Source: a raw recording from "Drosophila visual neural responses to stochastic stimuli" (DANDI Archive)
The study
The authors alter ion channel expression in single cell types of the fly motion-detection circuit, image neurons by two-photon microscopy while flies view visual stimuli, and ask how input timing sets the speed tuning of motion detection. T4 cells respond to moving light edges, T5 cells to moving dark edges.

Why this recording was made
It is one of many flies. Its label (T4T5_GC6f_Mi4) indicates a genetic control: Mi4 driver, no manipulation. In a living female's optic lobe, T4 and T5 neurons express GCaMP6f, brighter when calcium rises. Left panel: fluorescence, fixed contrast. Right panel: change from baseline (dF/F against each pixel's 25th percentile in this clip; black -37.9%, white +567.9%). The clip covers 0 to 59.69 s, the start of a longer session: 195 frames, each averaging 4 raw frames, about 0.31 s apart (assuming 13 Hz; the series header says 3 Hz). Averaging and smoothing hide faster events. The stimulus shown is not stored; stripes or uniform flicker are probably stray stimulus light. Motion correction can leave black margins and jumps. Scale is not recorded; orientation is uncertain; no structures are labelled.

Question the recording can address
Does T4/T5 calcium change during this minute, and if so where, when and for how long?

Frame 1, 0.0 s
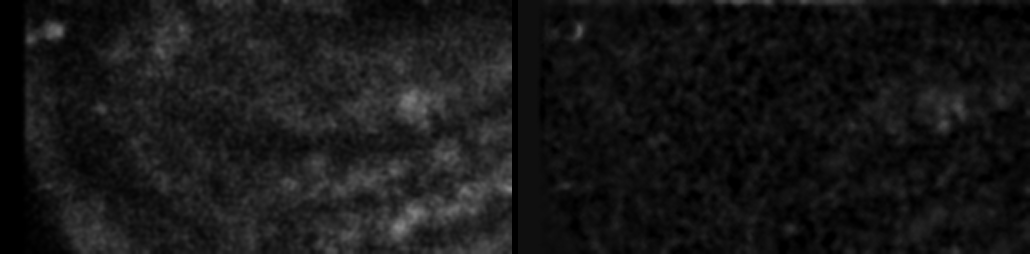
T4 and T5 neurons are the first direction-selective cells in the fly's motion pathway. From other work, T4 dendrites in the medulla compare inputs from neighbouring points in visual space, T5 dendrites do the same in the lobula, and both send axons to four lobula plate layers, one per preferred direction. Excitation arriving with suitably timed inhibition, including GABA from Mi4 onto T4, makes these cells respond best to one direction and a range of speeds. Depolarisation opens voltage-gated calcium channels, and GCaMP6f reports the calcium that enters. This fly's Mi4 cells are unmanipulated, so the circuit should show its normal behaviour.

At the start, most of the T4/T5 population sits near its resting calcium. Oblique bands of GCaMP6f-filled neurites, probably layered axon terminals although the neuropil is unlabelled, are visible in the fluorescence but barely stand out in dF/F, so their brightness mostly reflects indicator and neurite density. One compact patch above the bands is both bright and modestly above baseline, which could be local activity in a few terminals or a slight shift of bright tissue. The neuropil in the close-up shows only noise-level variation, giving a quiet reference for any later response.

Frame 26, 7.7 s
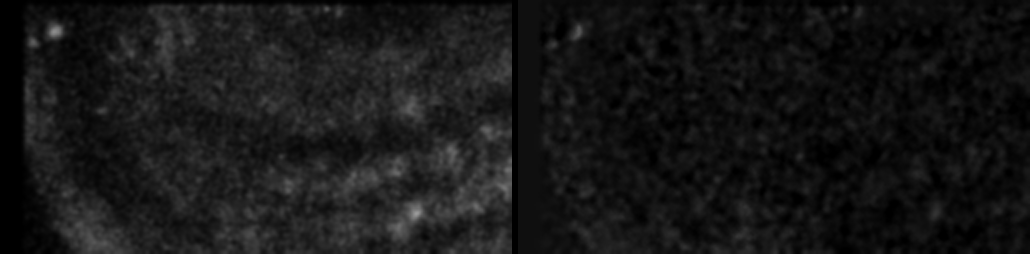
A small group of T4/T5 neurites clears its raised calcium within about 1.2 s, while weaker activity passes outward along the same band before the population comes to rest. The patch above the bands loses its dF/F signal, yet the same spot is still faintly visible in the fluorescence at 7.7 s. Because it dims in place, the earlier alternative of shifted tissue becomes less likely, though a small focal shift remains possible. The speed fits calcium being pumped out after a brief depolarisation and GCaMP6f, which decays within hundreds of milliseconds in other neurons, following it down.

As the patch fades, neurites farther along the band, at the edge of the imaged field, rise from 0.3 s and peak at 0.6 to 0.9 s, then stay weakly and unevenly raised until about 4 s. T4/T5 terminals are retinotopic, so these are probably different cells viewing different points in space. The field-wide background is steady, so nothing shows the screen changing here, and visual drive cannot be told from spontaneous activity. The lower bands stay bright but near baseline, as expected for dense, resting terminals.

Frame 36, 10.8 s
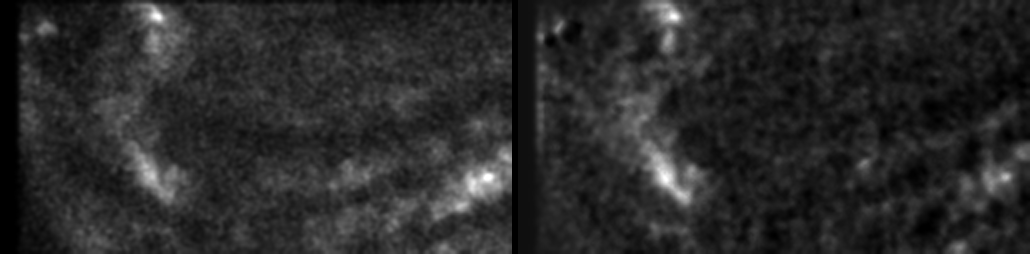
Successive groups of T4/T5 neurites now raise their calcium, each in a different place, as the screen probably brightens. The field-wide background climbs from about 8.0 s, even where there is little tissue, as stray stimulus light would. From 8.3 to 9.8 s a diffuse, weak rise comes and goes in the upper neuropil. From 9.2 s a lower band responds, first in one patch, then farther along the same band toward the field edge by 9.8 to 10.2 s, where it is still active at 10.8 s. Between 10.2 and 10.8 s a separate curved strip on the opposite side jumps several-fold above baseline.

Such ordered, local recruitment against a slow, uniform brightening would fit light edges crossing the retinotopic map, which in other work excite T4 rather than T5 (PMC5582866). This is a guess, since neither stimulus nor layers are identified. The strip's rise probably reflects depolarisation opening calcium channels in many neighbouring neurites. The other bands hold their positions, so sideways movement cannot explain it, though the outermost band dims and a small focal shift may contribute.

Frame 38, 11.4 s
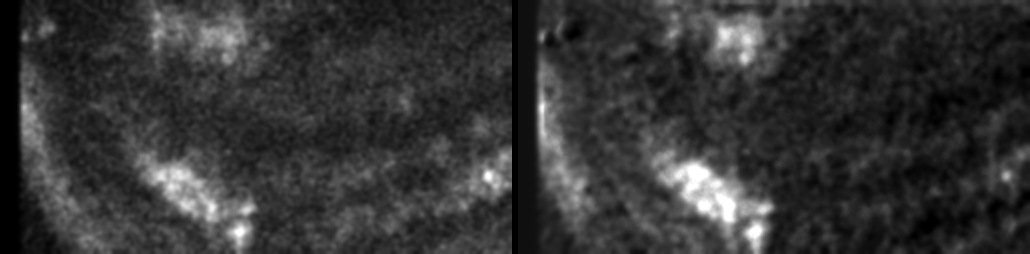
Activity in the T4/T5 population now travels, with new neurites raising calcium ahead while those behind recover. The curved strip active at 10.8 s broadens into a strongly raised patch by 11.1 s. By 11.4 s its activity has moved farther along the strip and includes fresh spots at the leading end, while the neurites where it began have faded. The upper group advances similarly toward the centre of the field, and a third, outer band turns on at the field edge at 11.1 s and extends along its length by 11.4 s.

This strengthens the guess of a moving pattern crossing the retinotopic map, each cell depolarising briefly in turn. The simultaneous sites could be dendrites and terminals in different neuropils, or successive stripes of one pattern. The small edge spot and the opposite band's bright spot stay in place, arguing against whole-tissue sliding, though local deformation or focal shift remains possible. That opposite band's dF/F falls toward baseline.

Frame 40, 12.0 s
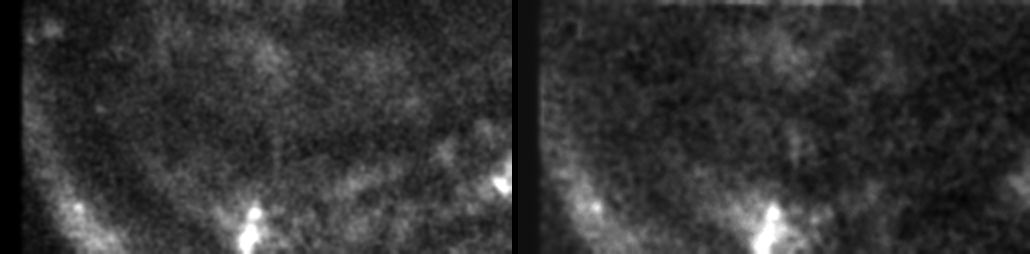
The wave of T4/T5 calcium is now passing out of much of the imaged tissue, with recovery following closely behind recruitment. Neurites in the main body of the curved strip, strongly raised at 11.4 s, weaken by 11.7 s and are near baseline at 12.0 s, while calcium stays very high in a compact cluster at the leading end. The outer band's active zone likewise progresses along its length, and the upper group steps toward the centre of the field as it fades.

Each site thus rises and falls within roughly a second, as expected if depolarisation is brief and calcium clearance and GCaMP6f decay follow. The cluster may be thick neurites or large terminals still being driven, or simply the last cells reached. The spots in the opposite band brighten again at 11.7 s, but by 12.0 s the whole tissue has shifted slightly, making their dF/F unreliable. That small shift cannot explain the strip's fading.

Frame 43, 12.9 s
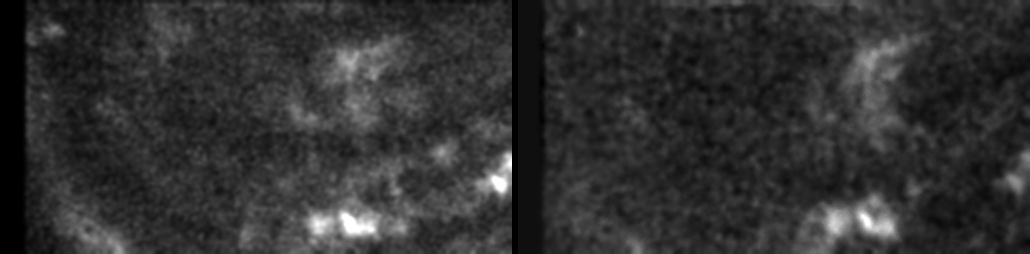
The wave of T4/T5 calcium continues into new neurites, so the compact cluster at the strip's leading end was not the last group reached, as I had suggested. By 12.3 s that cluster has largely recovered and several discrete spots beside it are active. By 12.6 and 12.9 s the strongest calcium lies still farther along, toward the opposite band, with sites behind it dimming. The spots are probably terminals or branches of neighbouring retinotopic columns, each depolarised in turn. Tissue shift is much smaller than this advance and the bright edge spot barely moves, so sliding cannot explain it.

The upper group almost disappears at 12.3 s, then a fresh, diffuse group rises farther along at 12.6 s and strengthens by 12.9 s. Meanwhile the outer band's activity recedes to the field edge. Parallel progression at the upper and lower sites fits one moving pattern mapped twice, perhaps onto dendrites and axon terminals, but this remains a guess.

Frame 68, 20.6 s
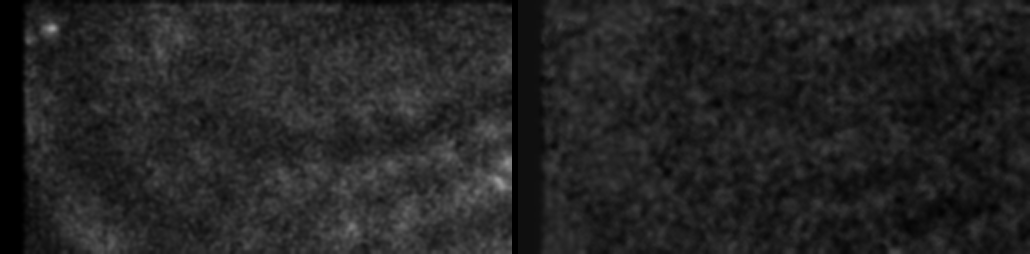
The T4/T5 population finishes its wave and returns to rest, ending a bout of local calcium rises that lasted roughly six seconds. The wave first takes one more step. As the discrete spots on the lowest band and the diffuse upper group fade, neurites in the outer stretch of the band above turn on, peak at 13.5 to 13.8 s and are near baseline by 14.8 s. A patch at the field edge stays raised slightly longer. The thin stripes along the bands at 14.2 and 16.6 s are less certain, because the compact spot at the opposite edge shows paired gain and loss, as a small tissue shift would give.

Apart from a weak patch at the upper margin at 15.4 s, no clear local response follows through 20.6 s. The field-wide background nevertheless stays high, even where there is little tissue, so it is probably stray stimulus light and not calcium. The cells thus recover while the screen stays bright, which suggests they answered an edge passing their receptive fields and not the light level itself. Spontaneous activity is now a poorer explanation. The bands look fainter by 20.6 s, probably through slight focal drift or the raised background, not calcium falling below rest.

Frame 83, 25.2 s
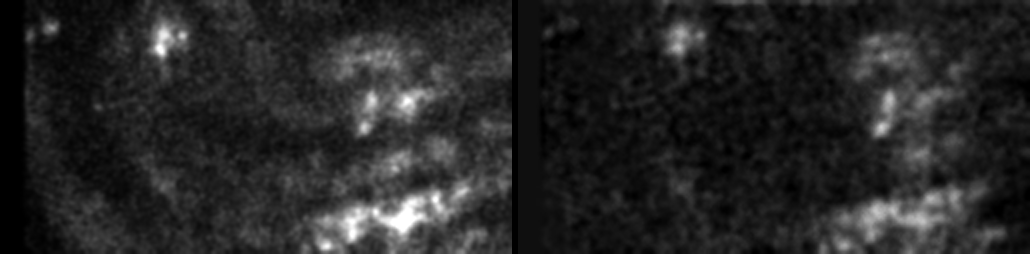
The T4/T5 population starts a second bout, this time as the screen probably darkens: the field-wide background falls steadily from about 21.5 s. Dark edges would excite T5 rather than T4. Neurites in an upper band and the lowest band rise together from 21.8 s, then weaken by 22.8 s as a thin curved strip on the opposite side turns on. Activity then shifts along this strip, reaching its lower part at 23.7 s and the tissue between strip and lowest band by 24.3 s, and by 25.2 s much of that band is strongly raised. This repeats the first wave's path, so a similar edge probably crossed the map in the same direction.

The outer band, strongly active in the first bout, stays silent. It may hold T4 dendrites in the medulla, which would ignore dark edges, whereas the strip and lowest band could hold terminals of both types in one lobula plate layer. A compact upper cluster turns on abruptly at 23.1 s, peaks at 23.4 s, halves by 23.7 s and then holds a plateau through 25.2 s, perhaps through sustained or repeated drive. New groups above the bands at 25.2 s probably belong to other columns or layers.

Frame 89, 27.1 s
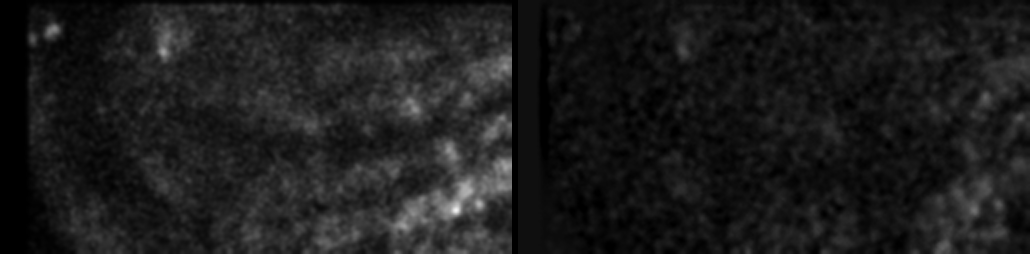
The T4/T5 population winds down its second bout, with recruitment continuing at the front as earlier responders recover. In the lowest band, raised calcium at 25.2 s spans a long stretch. By 25.8 to 26.2 s it is concentrated farther toward the field edge while the stretch behind falls to about a third of its peak or less, and at 27.1 s the edge neurites are still at about half their own peak. The band's neurites stay visible and nearly in place, so a tissue shift cannot explain this advance. It fits neighbouring columns depolarising in turn, probably as a dark edge crosses the retinotopic map, since the background light falls throughout and levels off near 27 s.

The groups above the bands mostly clear within about 0.6 s, while weaker rises appear in an upper band near the edge and in a short mid-field streak, which is gone by 27.1 s. The compact upper cluster fades more slowly, over one to two seconds. It lost half its first peak within about 0.3 s, so slow calcium clearance is an unlikely reason, and drive that tapers off gradually is more likely.

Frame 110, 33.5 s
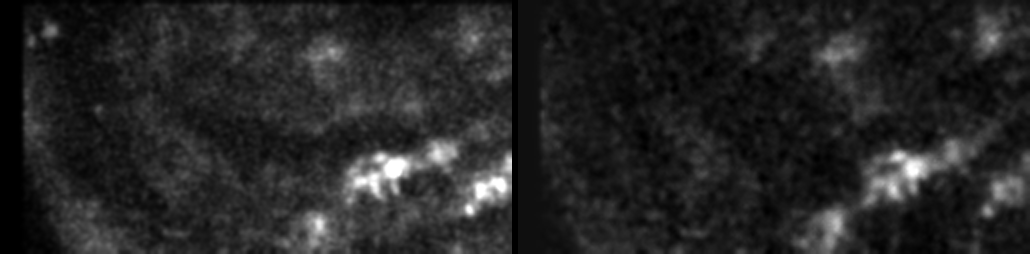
The T4/T5 population rests for a few seconds, then starts a third bout, recruiting several separate neurite groups at once as the background light climbs again from about 32.0 s. The edge remnant of the last bout shrinks to a small spot and is nearly gone by 30.2 s, and little is raised at 31.4 s. From 32.0 to 32.6 s a patch on the inner side of the curved strip and a patch at the inner end of the lowest band rise together. The band just above the lowest, still silent at 32.6 s, turns on at 32.9 s and is several-fold above baseline at 33.5 s, when the strip has weakened. Spots near the field edge and two upper groups have also turned on.

Renewed brightening suggests light edges and mainly T4 drive, as in the first bout. However, much of the lowest band that dominated the second bout is now quiet beside its strongly active neighbour, which responded little in both earlier bouts. If these bands are lobula plate layers, the motion direction may have changed, though different columns could also explain it. The slight tissue shift is too small to produce the rise.

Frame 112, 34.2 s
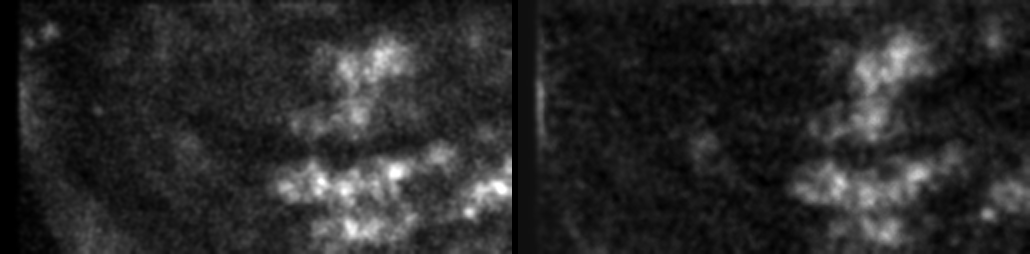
The third bout spreads to adjoining T4/T5 neurites within 0.6 s, and the two lower bands fill in opposite directions. In the lowest band, calcium rises from the inner end toward the field edge while the inner patch fades. Its neighbour instead recruits neurites inward, away from the edge, as its brightest cluster peaks at 33.8 s and then declines. In both earlier bouts the main wave ran the other way, from the curved strip toward the field edge, so this inward advance supports my suggestion that the motion direction had changed. The lowest band's response means that the layers, if that is what they are, do not divide the directions cleanly in these frames.

Above the bands, a new diffuse group rises at 33.8 s and persists at 34.2 s, when a larger group farther out joins it and the earlier upper spot fades. Active sites now lie roughly stacked across the tissue, perhaps neighbouring columns driven in several layers, or dendrites and terminals together. The opposed spread could reflect two edges or differently tuned cells. A slight tissue shift produces the thin line at the opposite margin but cannot explain these broad rises.

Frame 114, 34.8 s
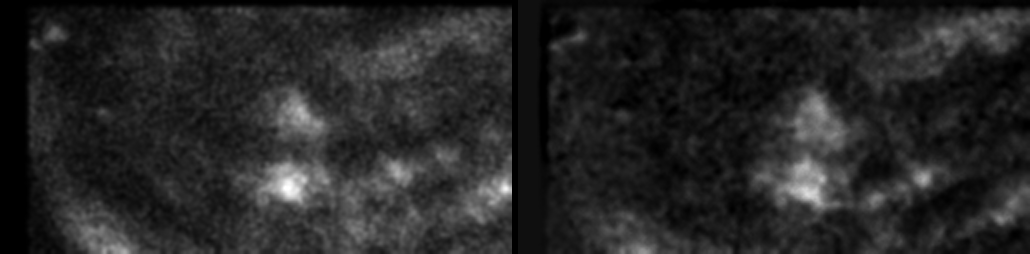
T4/T5 activity in the third bout now collapses from long stretches into a few local groups. In the band above the lowest, calcium at 34.5 s is strongest in a compact cluster at the inner end, while most neurites behind it recover, which continues the inward advance. A group just above it turns on in step at nearly the same position along the tissue, and the group it replaces fades. Both then weaken and spread by 34.8 s. The aligned pair could be one set of columns driven in two layers, or dendrites and terminals of the same cells.

The upper band does the opposite, its activity fading and moving outward toward the field edge. This could mean two edges, or one edge mapped with reversed orientation in two neuropils, as the second optic chiasm inverts the front-to-back axis between medulla and lobula (PMC6797552). The outer band, beyond the curved strip, also begins to rise at its lower end at 34.8 s, as it did not in the second bout. Blurring there suggests some tissue motion, so that rise and the clusters' dimming are less secure than the 34.5 s peak.

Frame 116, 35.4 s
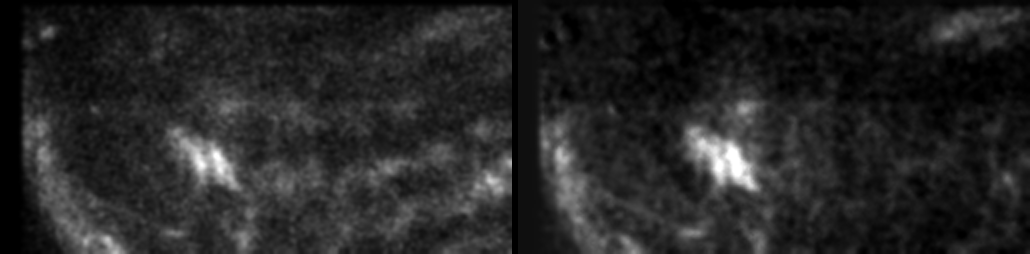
The third bout keeps moving inward, as T4/T5 neurites ahead of the last cluster depolarise while that cluster recovers. At 35.1 s the old cluster has largely dimmed and a separate one beside it, on the inner side of the curved strip, has turned on. By 35.4 s this new cluster is strongly raised and resolves into parallel oblique streaks, probably neighbouring columns' terminals or branches. Both lie in the tissue at once at 35.1 s, so this is recruitment, not sliding. The group above steps inward with it but weakens, as a paired layer or compartment responding less strongly might. The upper band's activity meanwhile keeps contracting toward the field edge.

The outer band's rise, uncertain at 34.8 s, is now clear and spreads upward from its lower end, the reverse of its first-bout course. The outer band has thus answered both times the background light rose and not when it fell, which strengthens the guess that it contains T4 dendrites. The tissue shifts slightly at 35.4 s, but much less than the band's width. A faint step in background at 35.4 s is probably stray stimulus light, so weak diffuse changes there are unreliable.

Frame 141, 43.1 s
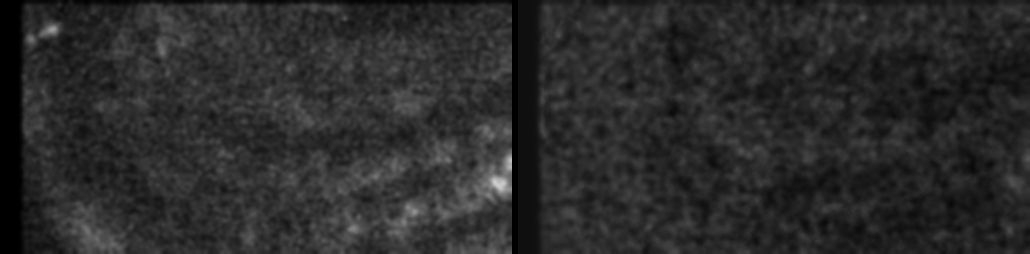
The T4/T5 population ends its third bout with a last run up the curved strip, then returns to rest; the bout lasted about six seconds. The strongly raised cluster on the strip's inner side peaks at 35.4 s and is mostly cleared by 36.3 s, while neurites farther up turn on, reaching the strip's upper end at 36.0 to 36.3 s. The outer band peaks at 35.7 s and recovers by about 36.6 s. This strip progression reverses that of the first two bouts, which supports opposite motion. Brief depolarisation followed by prompt calcium clearance again fits each site.

One late, weak response follows: a narrow column of neurites running across the bands rises from 36.9 s, peaks at 37.2 to 37.5 s and is gone by about 38.5 s, as does a small upper group near the field edge. Such alignment supports the idea that matching columns are driven in several layers at once. The background then stays bright with little local response through 43.1 s, so steady light alone does not hold calcium up.

The bands fade at 41.8 s and sharpen again at 43.1 s, probably through focal drift. A bright spot at the field edge at 43.1 s has only weak dF/F, so it may be renewed activity, the same drift, or a small step in stray light.

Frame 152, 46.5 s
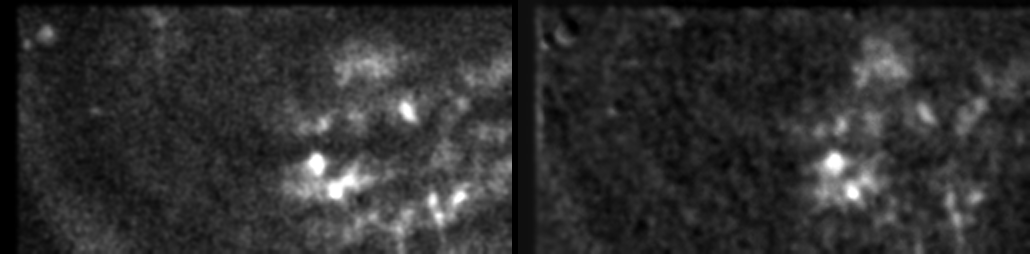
The T4/T5 population rests for about two more seconds, then starts a fourth bout that recruits neurites in several bands almost together, as the background light begins to fall from about 45.5 s. Through 45.2 s dF/F shows no clear local rise. At 45.8 s stretches of several bands near the field edge rise modestly, and branched neurites stand out in the lowest band. By 46.2 s calcium is several-fold above baseline farther inward, in two compact spots in the band above the lowest, while a diffuse upper group and scattered spots between them also turn on; by 46.5 s the spots' surroundings have joined.

This roughly aligned activation fits matching retinotopic columns being driven in several layers or compartments at once. Darkening suggests dark edges and T5 drive, as in the second bout. Yet the band above the lowest leads, as in the third bout, so the edge may move in the third bout's direction. The curved strip and the outer band stay quiet so far. The tissue shifts slightly, and refocusing may help the bands at 45.8 s, but neither explains such large, local rises.

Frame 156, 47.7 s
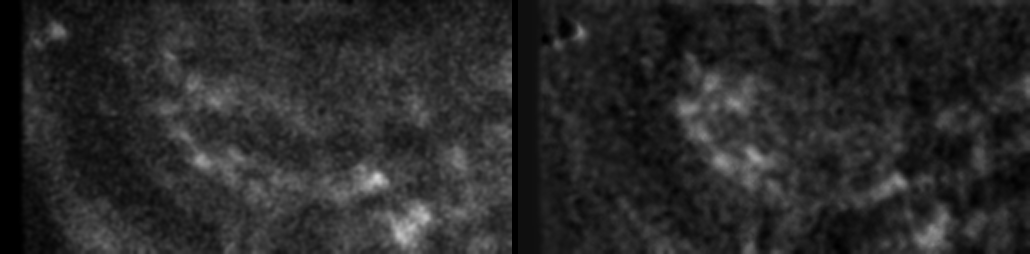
The fourth bout now sweeps inward through the T4/T5 population, each neurite group recovering as the next depolarises. The two compact spots give way to a diffuse patch within 0.3 s. This is fast for GCaMP6f decay, and tissue motion then also smears the edge spot, so focal shift or blurring probably contributes. Meanwhile the band above brightens at its inner end, and by 47.1 s both groups are extending inward and weakening. Fresh neurites rise farther in by 47.4 s, and by 47.7 s calcium is raised along a curved arc, including the inner side of the curved strip, with the earlier sites near baseline.

The tissue drifts the opposite way and much less, so sliding cannot explain this advance. The sweep follows the third bout's inward path, but while the background light falls instead of rising, so a dark edge moving in the same direction is a good guess. Terminals of T4 and T5 sharing a lobula plate layer would explain why one path serves both. The outer band again stays silent in the dimming light, as a band of T4 dendrites would. Neurites in the lowest band also remain raised near the field edge, perhaps from another edge.

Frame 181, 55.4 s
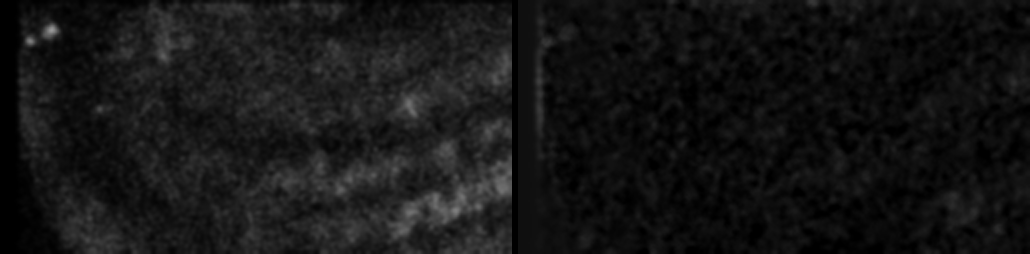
The T4/T5 population finishes its fourth bout within a few seconds of its onset and returns to rest. The wave first reaches one more group of columns: a patch at the arc's upper end, near baseline at 47.7 s, peaks at 48.0 to 48.3 s while neurites along the arc lose most of their raised calcium. The patch is at about half its peak by 48.9 s and a weak remnant by 50.2 s, and stays faintly visible afterwards, so its neurites remain in place while their calcium falls. Spots in the lowest band near the field edge also peak at 48.0 s and recover over about two seconds. The outer band shows at most a weak rise at its lower end.

The band signals at 50.2 s are less secure, because the spot at the opposite edge shows paired gain and loss, as tissue shift would give. A small band patch flickers weakly until about 53 s. The background light reaches its dark level by about 51 s, and by 55.4 s the bands are bright but almost flat in dF/F, so their neurites sit near resting calcium. Activity therefore stops once the screen stops changing, as after the earlier bouts, which suggests that the dark edge had passed these receptive fields.

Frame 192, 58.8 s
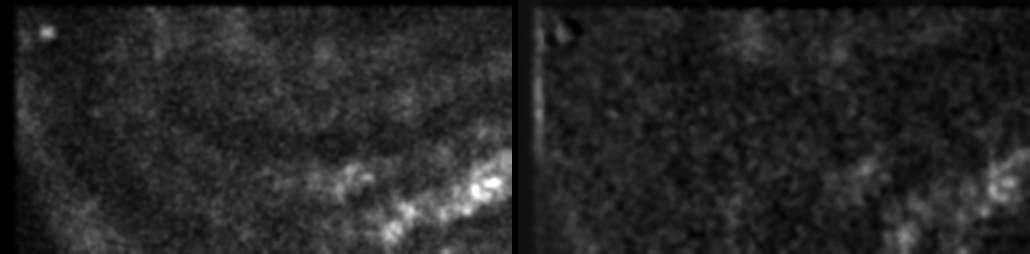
The T4/T5 population starts a fifth bout as the background light rises again from 56.6 s, recruiting neurites along the lowest band from its inner end toward the field edge. A brief patch at 56.0 s is gone by 56.6 s. Around 57.2 s a weak streak in the curved strip's region rises. Calcium at the lowest band's inner end is clearly raised by 57.5 s, and by 58.8 s bright, terminal-like spots nearer the field edge are strongest while the inner end stays active. The band above also responds farther outward by 58.2 s, whereas the upper groups shift weight the other way, inward.

This outward spread with rising light closely repeats the opening of the first bout, at 8.6 to 10.2 s, with the same neurites active in the same order about 48.6 s later. Such repetition makes spontaneous activity unlikely and fits a repeated light edge moving as in the first bout. Opposite progression in the upper tissue again fits two edges or a reversed map. The edge spot's paired gain and loss makes the fine stripes at 57.2 and 58.2 s unreliable, but a small shift cannot explain the lowest band's strong, local brightening.

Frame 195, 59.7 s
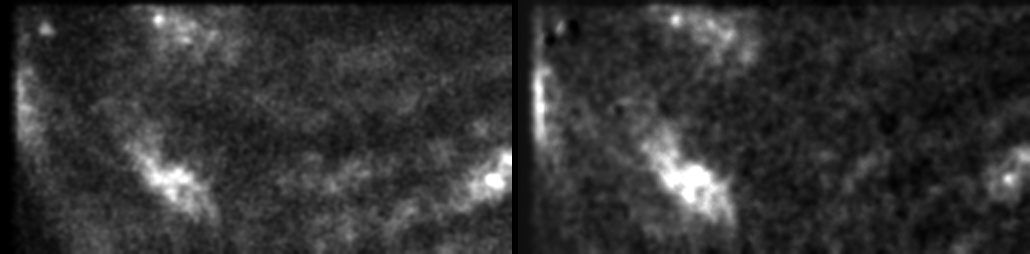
The fifth bout moves across the T4/T5 population, leaving the lowest band's inner end and recruiting the curved strip on the opposite side. The inner end has mostly recovered by 59.1 s. Neurites along the strip, near baseline then, rise by 59.4 s, and by 59.7 s a broader stretch is strongly raised, with the front farther along toward the bands. Many neighbouring neurites are probably depolarising in turn, their calcium entry outpacing clearance.

An upper group starts as small spots at 59.1 s and spreads toward mid-field, while the outer band at the field edge also brightens. This trio reproduces the first bout's pattern at 11.1 s almost exactly, 48.6 s later, so one recurring light edge mapped in several layers or compartments is now the likeliest cause. The outer band has responded in each of the three bouts with rising light and scarcely in the two with falling light, as T4 dendrites would. A small shift at 59.4 s may explain the lowest band's outer spots dimming and returning, but not the strip's rise. The clip ends before these cells recover.

